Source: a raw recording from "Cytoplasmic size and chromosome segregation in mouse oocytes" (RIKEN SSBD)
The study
The authors artificially decrease or enlarge the cytoplasm of mouse oocytes, film controls alongside, and test whether cytoplasmic size affects the acentrosomal spindle and chromosome behaviour in meiosis I.

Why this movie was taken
It is one recording of a collection made to compare oocytes of different cytoplasmic size. Whether this one is halved, doubled or a control was not recorded. It was not chosen for what it shows and may be uneventful. Left: confocal fluorescence, a maximum projection of 11 planes 4 µm apart. The archive names no markers; green (EGFP) is probably spindle microtubules and magenta (mCherry) probably chromosomes, both inferred. Right: transmitted light, middle plane only. There are 162 frames about 5.17 min apart, from 0 to 831.9 min; 35 are missing and black. The stage at the first frame is not recorded. Scale 0.119 µm per pixel in the original data, field 53 µm. Jumps of the whole field are probably re-centring by the microscope. Images are smoothed, gamma 0.8, with fixed contrast per channel; bleaching is uncorrected, and a weak channel may show mostly background. Depth is lost in the projection.

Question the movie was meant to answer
How do the spindle and chromosomes of this oocyte change in shape, arrangement and position over time, and when?

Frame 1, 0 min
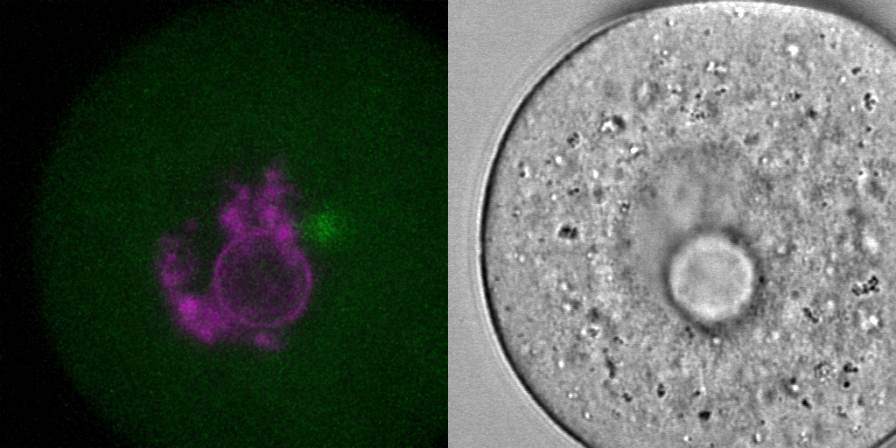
This is a mouse oocyte in prophase I arrest or just leaving it, with the nucleus (germinal vesicle) probably still intact. Transmitted light shows an organelle-poor nuclear area holding a sharp, round nucleolus about 10 µm across. Chromatin rims that nucleolus and extends in clumps along what is probably the nuclear periphery, the surrounded-nucleolus pattern typical of fully grown, meiotically competent oocytes; individual bivalents cannot be resolved. The presumed microtubule marker is diffuse in the cytoplasm and looks weaker in part of the nuclear area, as expected if the envelope still excludes it. One bright focus beside the nucleus is probably a microtubule-organizing centre (MTOC); there is no spindle.

Mouse oocytes lack centrioles. In other work, after Cdk1 activation breaks down the envelope, MTOCs fragment and microtubules grow around the condensing chromosomes, first as a ball and then as a bipolar spindle. The bivalents align over hours, the spindle moves to the cortex using actin, and anaphase I expels a small polar body.

The study asks how cytoplasmic volume, which sets the supply and dilution of components, affects this. The visible arc suggests a diameter near 60 µm, smaller than the usual 75–80 µm, so this may be a halved oocyte, but that is a guess.

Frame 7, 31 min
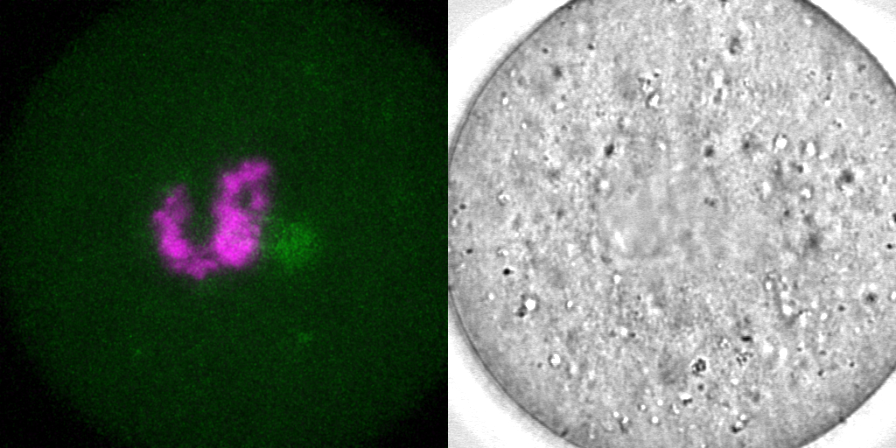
The oocyte undergoes germinal vesicle breakdown and commits to meiosis I. The nucleus was intact at first, with a distinct border and nucleolus. By 21 min the nucleolus looks paler and its chromatin rim slightly smaller, while the chromatin still spans about 26 µm at its longest. By 26 min the nucleolus and nuclear border are gone, leaving a faint organelle-poor patch, so the envelope probably opened between those frames.

Within that same step the chromatin draws into a compact, much brighter U, about 19 µm in longest extent and nearer 18 µm by 31 min, with its densest mass where the nucleolus sat. Condensation and loss of envelope attachments probably drive this, perhaps helped by actin; individual bivalents remain unresolved.

The presumed MTOC stays beside the chromatin as one focus about 5–6 µm long through breakdown. At 31 min faint presumed microtubule signal also stretches from it across the neighbouring chromatin, probably the first growth toward the chromosomes now that no envelope is in the way. Faint foci elsewhere in the cytoplasm may be smaller MTOCs. No microtubule ball surrounds the chromosomes yet, so spindle assembly lags behind breakdown, as in other mouse oocytes.

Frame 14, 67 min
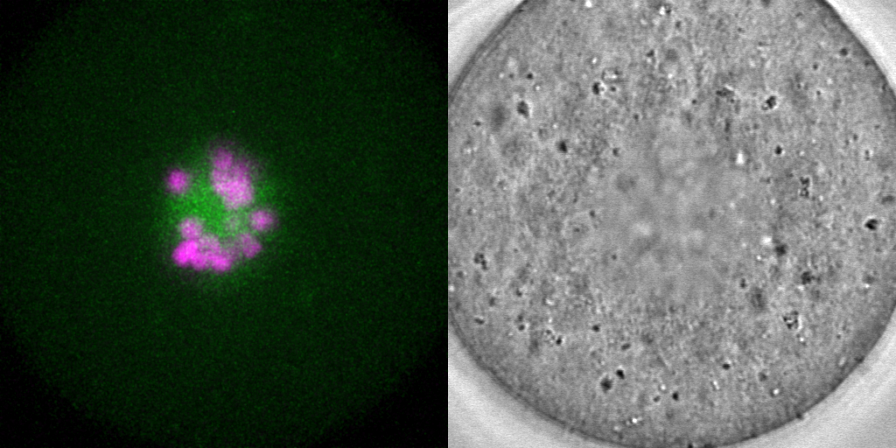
The oocyte builds its first microtubule ball and individualises its chromosomes, entering prometaphase I. At 36 min, 10–15 min after breakdown, faint presumed microtubule signal already fills the hollow of the chromatin U while the MTOC still sits beside it. By 67 min that separate focus is gone and a diffuse mass about 15 µm across lies among the chromosomes, without visible poles. The MTOC was probably drawn in and fragmented, while Ran-GTP from the chromatin probably promotes microtubule growth; the intervening frames are missing, so neither step was seen.

The continuous U has resolved into rounded bodies, the isolated ones about 3 µm wide and probably single bivalents, others still clustered. They lie mostly around the mass, as when growing microtubules push chromosome arms outward in other mouse oocytes, though projection could exaggerate this ring. An organelle-poor zone surrounds the assembly.

The oocyte outline now fits a diameter near 58 µm, strengthening the halved-oocyte guess.

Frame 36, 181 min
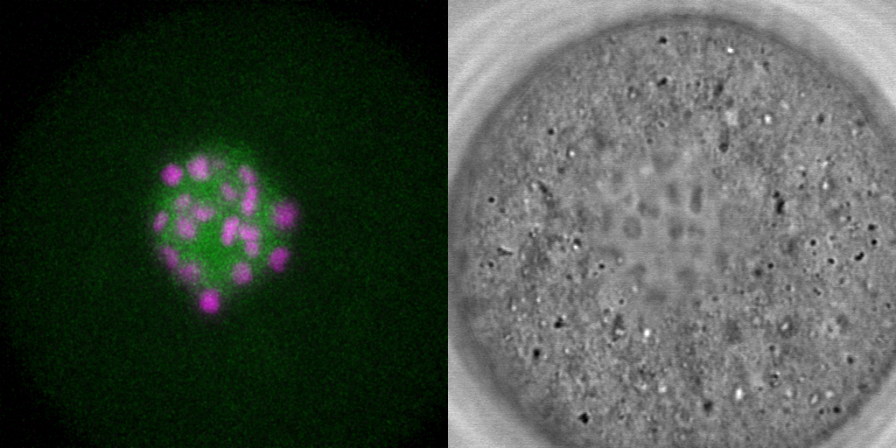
The oocyte enlarges its microtubule ball, stretches it for a time into an elongated body, and separates its bivalents, but 155 min after breakdown it again shows no clear bipolar spindle. The presumed microtubule mass grows from about 15 µm across to about 23 by 14.5 µm at 114–119 min. Chromosomes then line its two long sides and leave both ends nearly free, as in an early bipolar array seen from the side. From 124 min it shortens and rounds gradually, to about 18.5 by 16 µm at 181 min, where it has no convincing long axis or paired poles. Either an early axis formed, perhaps through kinesin-5 sorting of antiparallel microtubules, and was lost, or the array tilted toward an end-on view. The axis also swings round during the rounding, which fits turning, but depth is lost and the two cannot be separated.

The crowded chromosomes separate onto the rim by 88–103 min, then from 145 min appear increasingly across the whole face. About 18–20 bodies are now distinguishable, close to the expected 20 bivalents, several of them elongated. Microtubules and chromokinesins probably push and slide them, with few stable kinetochore attachments yet. Several are sharp in the transmitted mid-plane, so some probably lie inside the mass.

The assembly stays within roughly 4 µm of the oocyte centre, so cortical migration has not begun.

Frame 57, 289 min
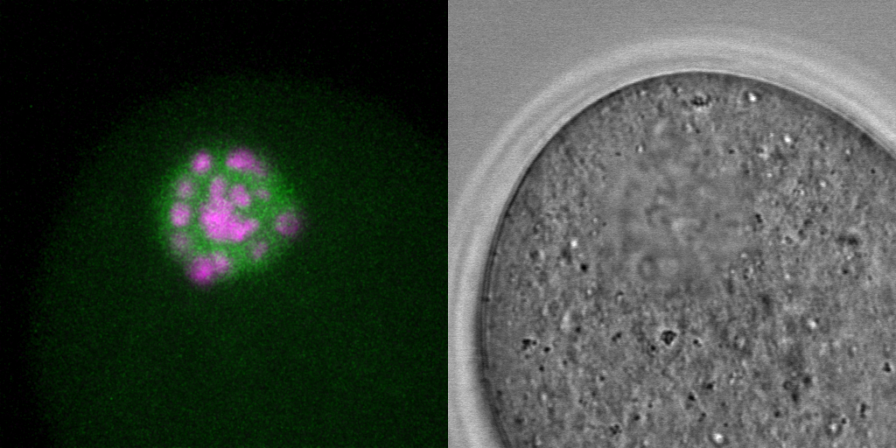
The oocyte shifts its still nearly round chromosome–microtubule assembly off-centre, and some bivalents gather in its middle. The chromosomes were about 4 µm from the oocyte centre at 181 min; by 289 min, about 4.4 h after breakdown, they lie roughly 13 µm away. The approach to the nearby cortex is gradual and mostly done by 269 min. This probably begins actin-driven cortical migration, though rolling of the oocyte could mimic part of it.

Some bivalents jut beyond the microtubules and are drawn back slowly: the stray at 181 min is still out at 186 min and back at the edge by 191–196 min, and the one at 238 min takes until about 253 min. The assembly therefore probably recaptures strays over 10–15 min. One body overhangs the edge in almost every frame, so not all are pulled in. From 269 min a central cluster forms, several bivalents wide, while others still ring the edge. This could be early congression, or bivalents stacked in depth.

The presumed microtubules, now about 16–17 µm across, show no paired poles. Either bipolarity is late, or a short bipolar spindle is being viewed end-on, which would also give a rosette of chromosomes; this projection cannot decide.

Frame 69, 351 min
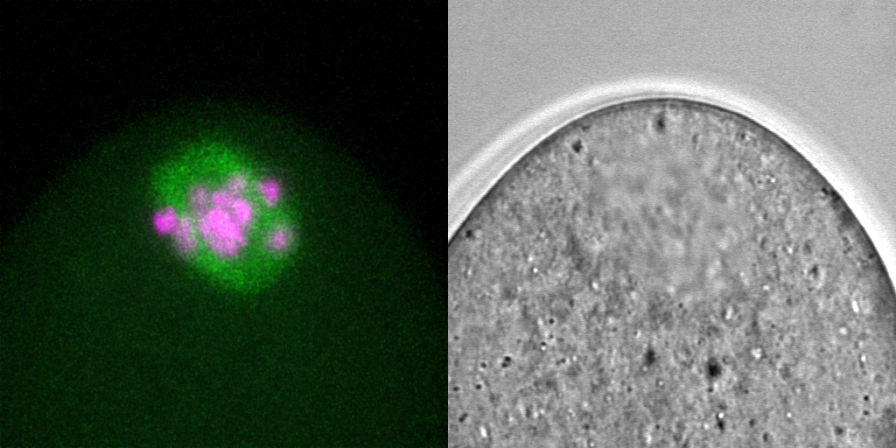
The oocyte now has a clearly bipolar spindle, about 5.4 h after breakdown. Until 320 min the bivalents form a rosette on a nearly round microtubule mass; by 331 min chromosome-poor microtubule regions emerge at opposite ends. At 351 min the presumed microtubules form a broad barrel about 19 µm long and 13 µm wide, with blunt poles, as expected without centrosomes.

The bivalents occupy a loose, uneven band across the middle, about 14 µm wide, with several at its edges. Balanced pushing and pulling from both poles probably holds them there, but alignment is incomplete.

Kinesin-5-driven sorting may have elongated the ball, or an existing spindle may have tilted from end-on to side view. The earlier rosette and matching band width favour tilt, and the changing oocyte outline suggests rolling or deformation. The onset of bipolarity therefore remains uncertain.

The leading pole now lies about 5 µm from the cortex, but the chromosome mass has moved little closer. Anaphase has not begun.

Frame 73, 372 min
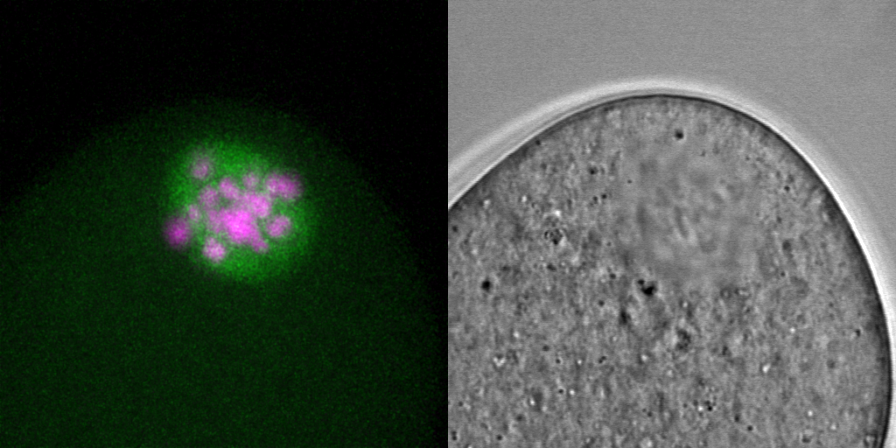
The oocyte's barrel-and-band arrangement becomes less distinct within about 15 min, and its bivalents again look like a loose rosette. The band is still as sharp at 357 min as at 351 min, with chromosome-poor microtubules on both sides. From 362 min the crowded central bivalents open out, leaving a dense core surrounded by separate bodies at 372 min. One now lies where the outer, cortex-facing pole had been clear.

The presumed microtubule mass shortens only slightly over this time, by about 1 µm to roughly 18–19 by 14–15 µm, and it stays elongated along nearly the same axis. The spindle has therefore probably kept its two ends. A bipolar spindle tilting part of the way toward an end-on view would explain both changes, since bivalents at the plate edge would then project over the pole. Poorly attached bivalents being pushed poleward could add to it. The shifting oocyte outline and mid-plane organelles fit rolling but do not prove it.

The assembly stays about 5 µm from the cortex at its nearest edge, so net migration is slow or paused. No homologue sets separate: this is still prometaphase I.

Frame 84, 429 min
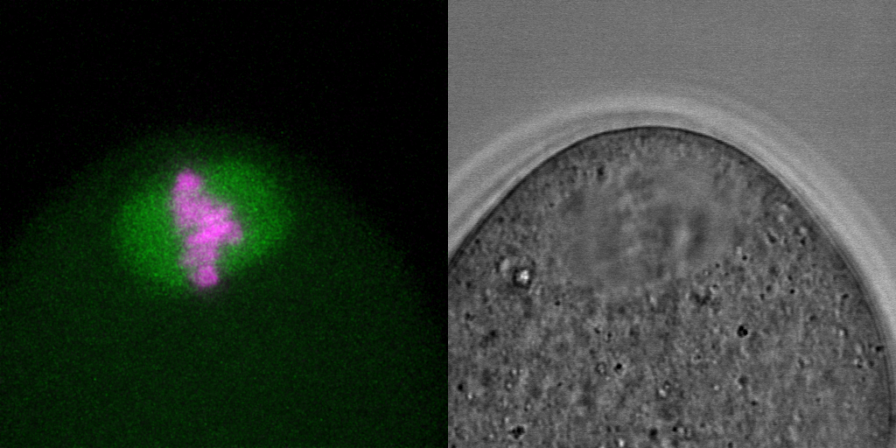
The oocyte shows a clearly bipolar spindle again, brings its bivalents into a tighter plate, and turns the spindle parallel to the cortex, approaching metaphase I about 6.7 h after breakdown. The bivalents remain scattered until 393 min, gather by 403 min, and form a distinct transverse band by 408 min. At 429 min this uneven plate is about 14 µm long and mostly 5–7 µm thick, with one cluster bulging toward a pole, so alignment still looks imperfect. The presumed microtubules extend about 21 µm between broad, chromosome-poor ends.

Tilting of a bipolar spindle back into side view could explain much of this rapid recovery. The plate is narrower than at 351 min, however, so biorientation and balanced kinetochore forces have probably also improved alignment.

The spindle axis was oblique at 351–372 min, about 40–60° from the line to the nearest cortex, with one pole leading. By 393–429 min it lies roughly parallel to the cortex, its closest side about 3–4 µm away. The spindle therefore turned relative to the cortex, though tilt in depth could contribute. The chromosome mass comes only slightly nearer, so this is mainly a change of orientation. No homologues visibly separate.

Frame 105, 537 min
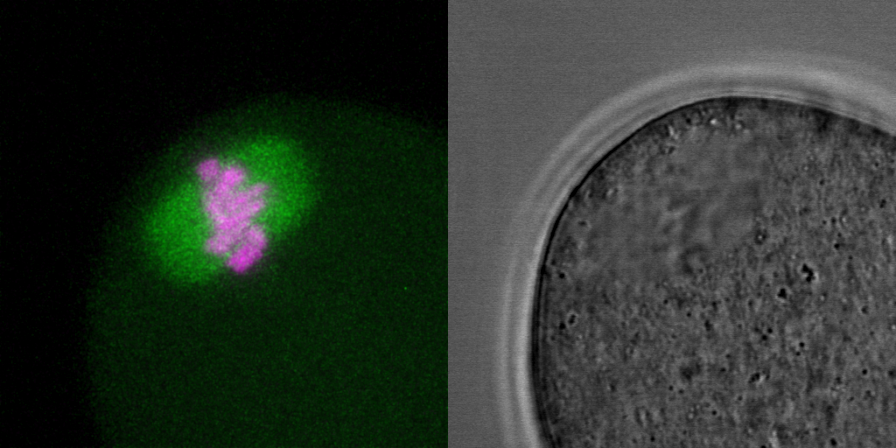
The oocyte holds a bipolar spindle in late prometaphase to metaphase I for the whole 108 min, now about 8.5 h after breakdown, without entering anaphase. The spindle is about 22 µm long at 537 min, with blunt poles, and is slightly slimmer, about 14 µm wide. This sustained bipolarity favours tilt over lost bipolarity for the earlier rosette, but does not prove it.

The bivalents keep shifting within a plate still about 14 µm long and 6–7 µm thick. One leaves the plate in steps, bulging at 460 min and lying clear of it at 475 min, and is back at the plate by 486 min, when it or a neighbour still juts poleward. Another stands clear at 512–517 min, and by 537 min no separate body remains. Excursions of this kind last roughly 10–20 min and are probably corrected by re-attachment and pulling. Several bivalents now look elongated along the spindle axis, suggesting tension on bioriented homologues. Unstable attachments could keep the spindle checkpoint active, though slow APC/C activation could also cause the delay.

The spindle stays roughly parallel to the cortex, and the chromosome mass comes no more than about 1 µm closer, within the uncertainty from rolling or deformation. Cortical migration therefore remains nearly stalled.

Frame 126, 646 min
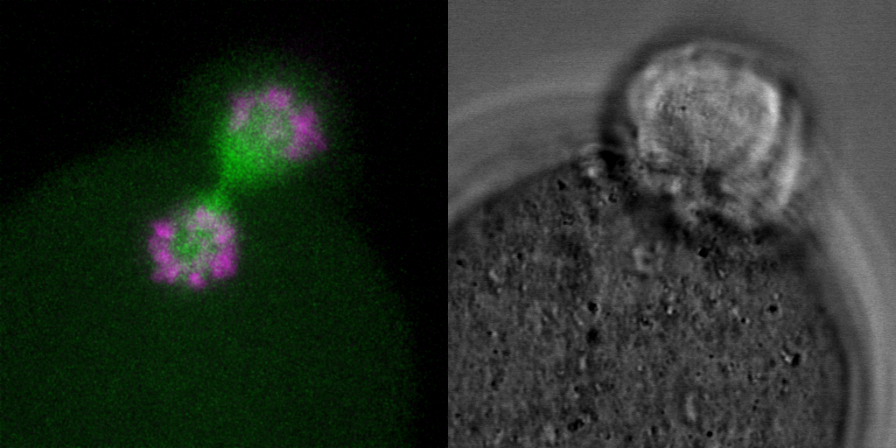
The oocyte enters anaphase I and extrudes its first polar body, so cytokinesis is nearly finished by 646 min. The plate and the spindle's orientation parallel to the cortex hold until 553 min. By 563 min, 8.8–9.0 h after breakdown, two homologue sets lie about 14 µm apart, so onset falls within that 10 min step. No lagging chromosomes are visible between the sets at 563–568 min, although equal segregation cannot be counted.

At 563 min the axis is still roughly parallel to the cortex, and the cortex forms two organelle-poor bulges with a cleft between them over the midzone. By 568 min one large protrusion holds one set, the other bulge is gone, and the spindle crosses the cortex. The spindle therefore rotates during anaphase; rolling alone is unlikely, because its angle to the local cortex changes. The second meiotic division uses a similar sequence: two protrusions form, then furrow ingression and Ran/Cdc42-dependent cortical attraction of the chromatids tip the spindle until one set leaves (PMC8448345). In meiosis I most spindles are reported to start anaphase perpendicular to the cortex (PMC6168559), so this route is a minority one there.

The sets reach about 19 µm apart at 568 min and 23–24 µm by 589 min. The midzone signal roughly doubles by 574 min, probably as antiparallel bundles, and narrows from about 12 to 7 µm at 568–574 min and to a 2–3 µm bridge by 641–646 min, as an actomyosin ring would cause.

Both sets then open into rings around microtubules, without visible nuclei. The egg is probably starting its meiosis II spindle.

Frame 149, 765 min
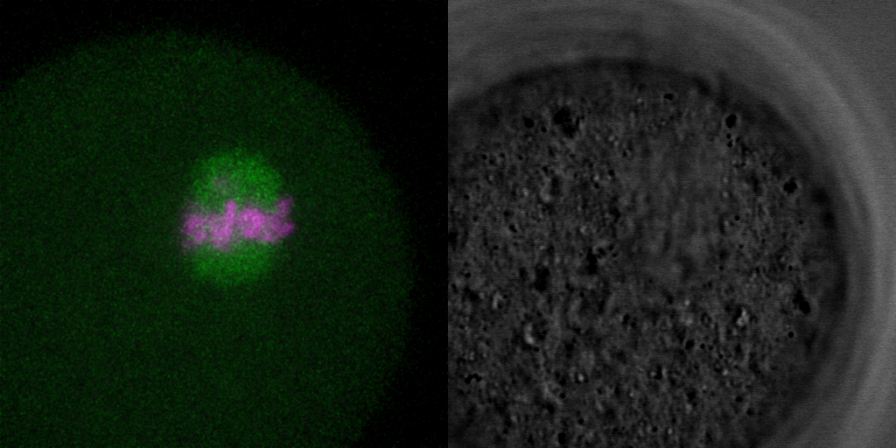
The egg builds a bipolar meiosis II spindle and reaches a metaphase II-like state, without forming visible nuclei. The midzone bridge is no longer distinct by 651 min, and by 687 min the polar body looks separate. At 651–661 min the egg's chromosomes form a ring around a bright microtubule core, as in a short spindle seen end-on. Chromosome-poor microtubule ends flank the scattered chromosomes by 667–677 min, about 1.7–2 h after anaphase onset, far sooner than the clear barrel in meiosis I. Inherited spindle microtubules probably help, and in other mouse oocytes meiosis II cytoplasm carries more Prc1 and can form poles without kinetochores (PMC7253481). The chromosomes remain loosely arranged until about 749 min, then form a transverse plate about 13 µm long and 6 µm thick by 765 min. Tilt may exaggerate this, and a faint patch in one half-spindle may be a stray. The spindle, about 16–17 µm long, is shorter than in meiosis I.

The polar body also builds a spindle-like array about 24 µm long. Its chromosomes are spread along it at 667–677 min and mostly gathered in the middle by 687–698 min, with strays near the ends, so its cytoplasm probably remained M-phase-like before it left view. The polar body's shift across the egg shows rolling, so the spindle's apparent distance from the cortex may be projection. Emi2 normally imposes metaphase II arrest, but that cannot be confirmed yet.

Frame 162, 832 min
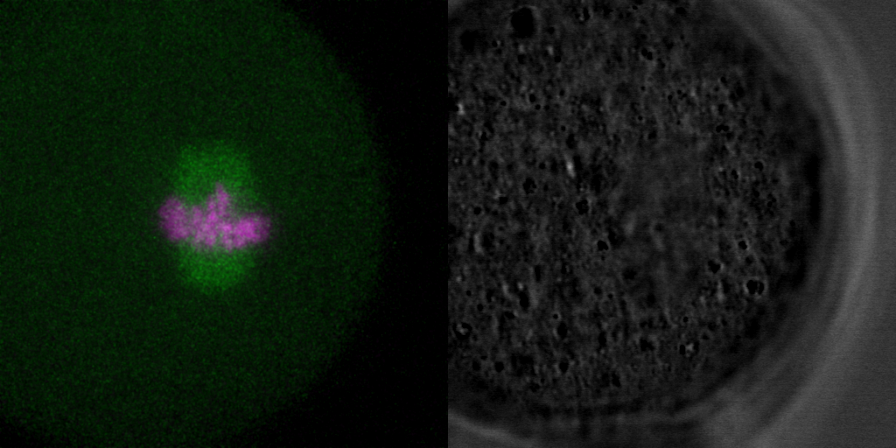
The egg refines its meiosis II plate and still shows no anaphase II, about 4.5–4.7 h after anaphase I began. The faint patch of 765 min proves to be a real stray chromosome or small group. It is a distinct body within one half-spindle from 770 min, is still separate at 785 min, when other chromosomes also jut that way, and has joined the plate by 796 min. Kinetochore attachment and chromokinesins probably brought it back.

Shorter excursions continue, toward the opposite pole at 801–811 min and from the plate's middle at 832 min, so chromosomes still oscillate or adjust attachments. The presumed microtubules lengthen from about 17 to 18.5 µm and slim slightly, leaving the 13–14 µm plate overhanging both sides; tilt could contribute.

Stable bipolarity without sister separation fits Emi2-dependent metaphase II arrest, but an hour cannot prove arrest. An organelle-poor zone around the spindle reaches the mid-plane, so its roughly 13 µm distance from the nearest visible cortex may be partly real, not just projection.

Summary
A mouse oocyte builds its meiotic spindle without centrosomes: microtubules assemble around chromosomes, become bipolar, align bivalents and separate homologues unequally. This oocyte lost its nuclear envelope at 21–26 min, as its chromatin condensed. By 67 min it had a microtubule ball, and by 88–103 min separate bivalents lay around it. The mass stretched to about 23 µm with chromosome-poor ends at 114–119 min, then looked rounder by 181 min. The assembly shifted off-centre, mostly by 269 min. A bipolar barrel with a chromosome band was visible at 351–357 min; a looser rosette at 372 min was probably a partial tilt, because the microtubules stayed elongated. A transverse plate returned by 408–429 min, now with the spindle parallel to the cortex, and persisted to 553 min while bivalents kept adjusting. Anaphase I began between 553 and 563 min; the spindle then swung across the cortex by 568 min, a polar body was extruded, and the bridge was no longer distinct by 651 min. Without visible nuclei, the egg organised a meiosis II spindle by 667–677 min and a plate by 765 min. It had not entered anaphase II by 832 min, consistent with, but not proof of, metaphase II arrest.

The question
The movie answers the question partly. It clearly shows the order from ball to bipolar spindle, then plate, homologue separation and second spindle. Breakdown is timed to one frame interval and anaphase onset to 10 min. The start of bipolarity remains uncertain: an elongated array appeared at 114–119 min, and end-on views could explain the rounder masses and rosettes that followed. Position is the weakest part before anaphase: the off-centre shift by 289 min and its later pause could include rolling, and depth is lost. One oocyte of unrecorded treatment cannot show an effect of cytoplasmic size. Its roughly 58 µm diameter only suggests halving; two other oocytes of the collection, also of unrecorded treatment, measure about 60 µm.

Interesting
1. The spindle lay parallel to the cortex when anaphase began; two cortical bulges flanked a cleft over its midzone at 563 min, and by 568 min it crossed the cortex with one set in a single protrusion. This resembles meiosis II, where furrow ingression and cortical attraction tip the spindle (PMC8448345), whereas most meiosis I spindles are reported to start perpendicular (PMC6168559). Another oocyte of the collection also turned from parallel during anaphase. Confidence is fairly high for rotation, low for the mechanism. Faster 3D imaging with cortical landmarks, with and without RhoA or Cdc42 inhibition, in oocytes of known volume, would test it.

2. The polar body formed a spindle-like array with central chromosomes, suggesting that its cytoplasm stayed M-phase-like. Confidence is moderate, because the markers are inferred and the body left view. A Cdk1 activity sensor, with tubulin and kinetochore staining, could test whether it is a functional spindle.

3. Outlying chromosomes rejoined the plate in both meioses (475–486, 517–537 and 785–796 min), and no laggards were visible at 563–568 min. The oocyte may correct alignment late, while checkpoint signalling delays anaphase I. Confidence is fairly high for realignment, low for checkpoint control. Kinetochore tracking with Mad2 imaging and Mps1 inhibition, followed by chromosome counts in oocytes of known volume, would test this.

